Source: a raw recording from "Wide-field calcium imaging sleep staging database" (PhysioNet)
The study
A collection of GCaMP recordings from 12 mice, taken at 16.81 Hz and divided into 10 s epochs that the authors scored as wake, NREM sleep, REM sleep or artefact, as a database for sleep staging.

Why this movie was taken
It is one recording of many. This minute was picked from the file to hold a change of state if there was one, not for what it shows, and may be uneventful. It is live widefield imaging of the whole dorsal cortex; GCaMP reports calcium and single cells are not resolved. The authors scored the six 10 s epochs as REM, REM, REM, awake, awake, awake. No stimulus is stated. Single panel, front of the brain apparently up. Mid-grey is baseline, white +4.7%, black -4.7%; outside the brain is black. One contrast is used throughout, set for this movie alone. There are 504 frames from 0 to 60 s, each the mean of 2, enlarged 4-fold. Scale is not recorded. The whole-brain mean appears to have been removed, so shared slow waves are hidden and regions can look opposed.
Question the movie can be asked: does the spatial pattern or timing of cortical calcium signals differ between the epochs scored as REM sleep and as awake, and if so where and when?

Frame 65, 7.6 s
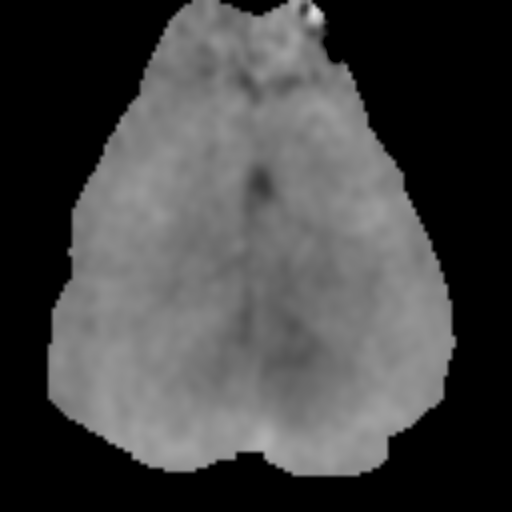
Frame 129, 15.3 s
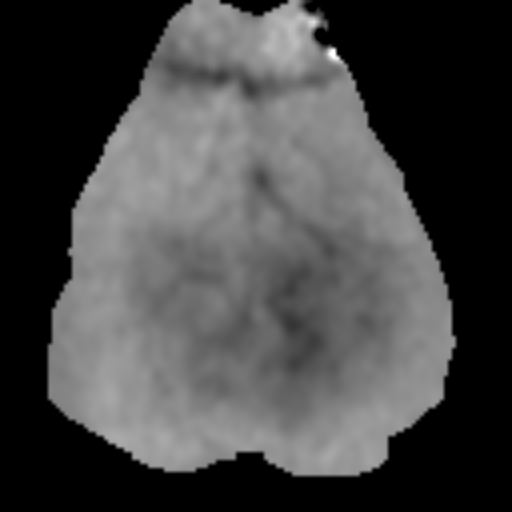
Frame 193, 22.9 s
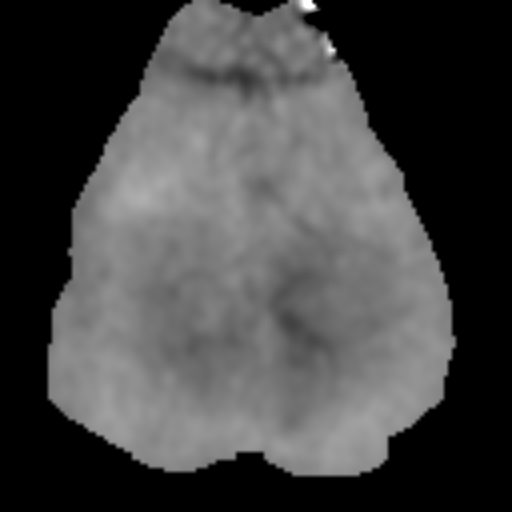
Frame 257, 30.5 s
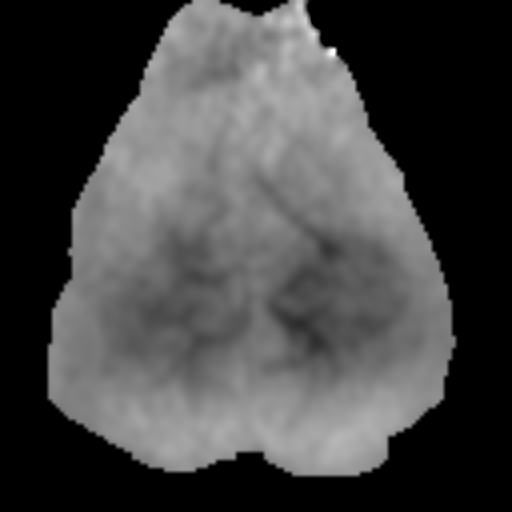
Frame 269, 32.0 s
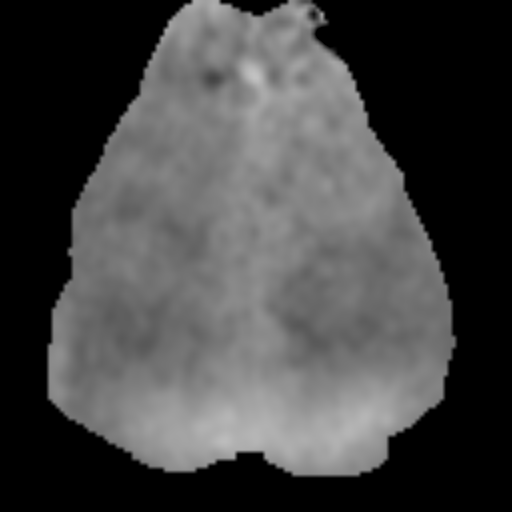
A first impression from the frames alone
Surface vessels reverse contrast in place between scored REM and wake. Seen: the oblique line is dark at 8.5-30.5 s, nearly absent at 32.0 s, back briefly at 32.4 s, and bright on the same course from about 38.9 s to the end. The opposite streak and the chevron that becomes the ring edge follow the same order. Known: vessel lumens hold no GCaMP and blood absorbs its light. Inference: a haemodynamic term, or an over- or under-corrected one, flips sign and tracks the parietal change, so much of the apparent state pattern may be vascular. Notes say another minute from this mouse flips the opposite way, so a fixed rule of constriction on waking does not explain it.

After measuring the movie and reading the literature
Brain-surface vessels flip contrast after REM sleep ends
In one mouse, surface blood vessels in the calcium movie turned from dark to bright in place as REM sleep gave way to waking, and turned the opposite way in another recording of the same change, so part of the apparent brain-state signal may be blood or processing rather than calcium, which these processed movies cannot settle.

The deciding tests could not be run: there is no raw fluorescence, reflectance, pre-subtraction signal, GFP control or movement record. What follows separates what is seen from what is inferred.

Seen. In fc6 the oblique surface line, the opposite streak and the parietal chevron are darker than their flanks during the epochs scored REM and brighter during later waking, on the same course. The oblique line averages -0.51% before 30 s and +0.84% after 40 s, with no frame of the wrong sign. Symmetric, stationary profiles rule out lateral motion. The vessels do not switch together: the chevron trails the oblique line by 5.6 s (4.5 to 7.9).

The flip is clear in 2 of 3 REM-to-wake minutes, all from one mouse, and those two have opposite signs. The fc7 step map mirrors fc6 (r=-0.85 overall; -0.58 fine, shifted maps at most 0.14). The third minute, fc12, is weak in the fc7 direction (-0.35), and NREM/wake fc5 shows no match (0.02). Averaging, enlargement and contrast could not reverse a line; whole-brain mean removal or undocumented correction could contribute.

Inferred. A pattern whose sign is not tied to the scored state is a poor candidate for a neural signature of REM or waking. I favour a slow blood-absorption residue (about 65% for the vessels). Arterioles constrict within seconds on waking from REM, which suits fc6; fc7 then needs over-correction or a different vascular response, neither shown. A related pipeline uses an emission-side reference only. Mean removal from vessel pixels is the main rival (about 20%): it probably explains faster vessel flicker, when vessels brighten as parietal cortex darkens in fc12 and fc5. Unequal timing and unequal fc7/fc6 ratios, including a midline that does not reverse, speak against one global scalar.

Against the contamination reading. Slow vessel-parietal correlation is 0.97-0.98 in fc6 and fc7, but that is largely one shared step in each. Within states it is positive in those two movies and negative in fc5 and early fc12. Parietal cortex trails the oblique line in fc6 and leads it in fc7, where it changes abruptly while vessels are slow. Regression leaves either 0.16 or about 2.1 of the 3.52 right parietal step. How much of the parietal change is vascular is therefore unknown, and 'much of the pattern' is not demonstrated.

Nearest paper opened: PMC5003860, which shows vessel artefacts in uncorrected widefield GCaMP. What remains new is only the opposite sign in two recordings of one mouse. The accessible record is silent. This is a caution for users of these recordings, not a biological finding.

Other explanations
1. Whole-brain mean removal acting on vessel pixels that carry little calcium signal (they show minus the global signal). About 20% as main cause. For: at 0.4-1.5 Hz vessels are bright when parietal cortex is dark in fc12 (r -0.79) and fc5 (-0.45); and fast vessel maps in fc6 partly resemble the step (fine r 0.33-0.45). Against as sole cause with one scalar: unequal timing; unequal fc7/fc6 ratios (oblique -0.46, streak -0.53, chevron -0.35, anterior midline -1.55, posterior midline +0.28); one fine-scale mode holds only 64% (fc6) and 57% (fc7) of held-out variance, with reproducible further modes, although those may be other signals. It was not simulated, since the removed mean is not available.
2. Focus or axial shift, about 7%: also symmetric. Against: unequal timing and midline sign. Needs raw images.
3. Purely neural parietal change with vessels reflecting surrounding light, about 5%: vessels change more than their flanks.
4. Lateral motion, about 2%: symmetric fixed profiles.
5. Display or file error, about 1%: one contrast per movie, no repeats.
6. Constriction on waking with one fixed correction error: rejected, fc7 has the opposite sign.

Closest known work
Nearest: PMC5003860 (opened; Ma 2016): widefield GCaMP shows strong vessel artefacts from haemoglobin, removed after correction. Same artefact class; not sleep, no sign reversal in the passages read.
PMC7758068 (opened; Turner 2020): same REM-to-wake transition; REM dilation, then constriction within seconds. Blood measured directly, no GCaMP vessel map.
PMC9941497 (opened): pial artery dilation in REM, constriction on awakening; one consistent direction.
PMC5648115 (opened): ratiometric correction and global regression; no vessel residue at sleep transitions in the passages read.
PMC12119086 (opened): GFP controls give activity-sized, regionally uneven signals; not sleep.
PMC9653484 (opened): REM/wake widefield calcium; masks large vessels, regresses the global signal, occipital activation in REM.
PMC11177117 (opened): describes correction methods.
Left as new: only that one vessel map takes opposite signs at the same scored transition in two recordings of one mouse.

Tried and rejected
- Lateral drift: rejected by profile symmetry.
- Chance map match: rejected for fc7 and fc12 by shifted maps, not for fc5.
- One global scalar as sole cause: disfavoured by timing, ratios and modes.
- The 56.5 s whole-tree flash as the same event: rejected, r 0.15 with the step; posterior midline +0.57 in the flash, -0.30 in the step.
- Lag as evidence of cause: order reverses between fc6 and fc7; derivative lags 0.71 and 0 s.
- Vessel regression to recover true calcium: depends on the slope.
- General vessel-parietal coupling in this mouse: not found, negative in fc5 and, within states, in fc12.
- Could processing have made it? Averaging pairs of frames, 4-fold enlargement and one contrast per movie cannot reverse a line's sign. Removing the whole-brain mean, and the undocumented correction, could contribute. The choice of minute selects for a state change, so the rate is not representative.

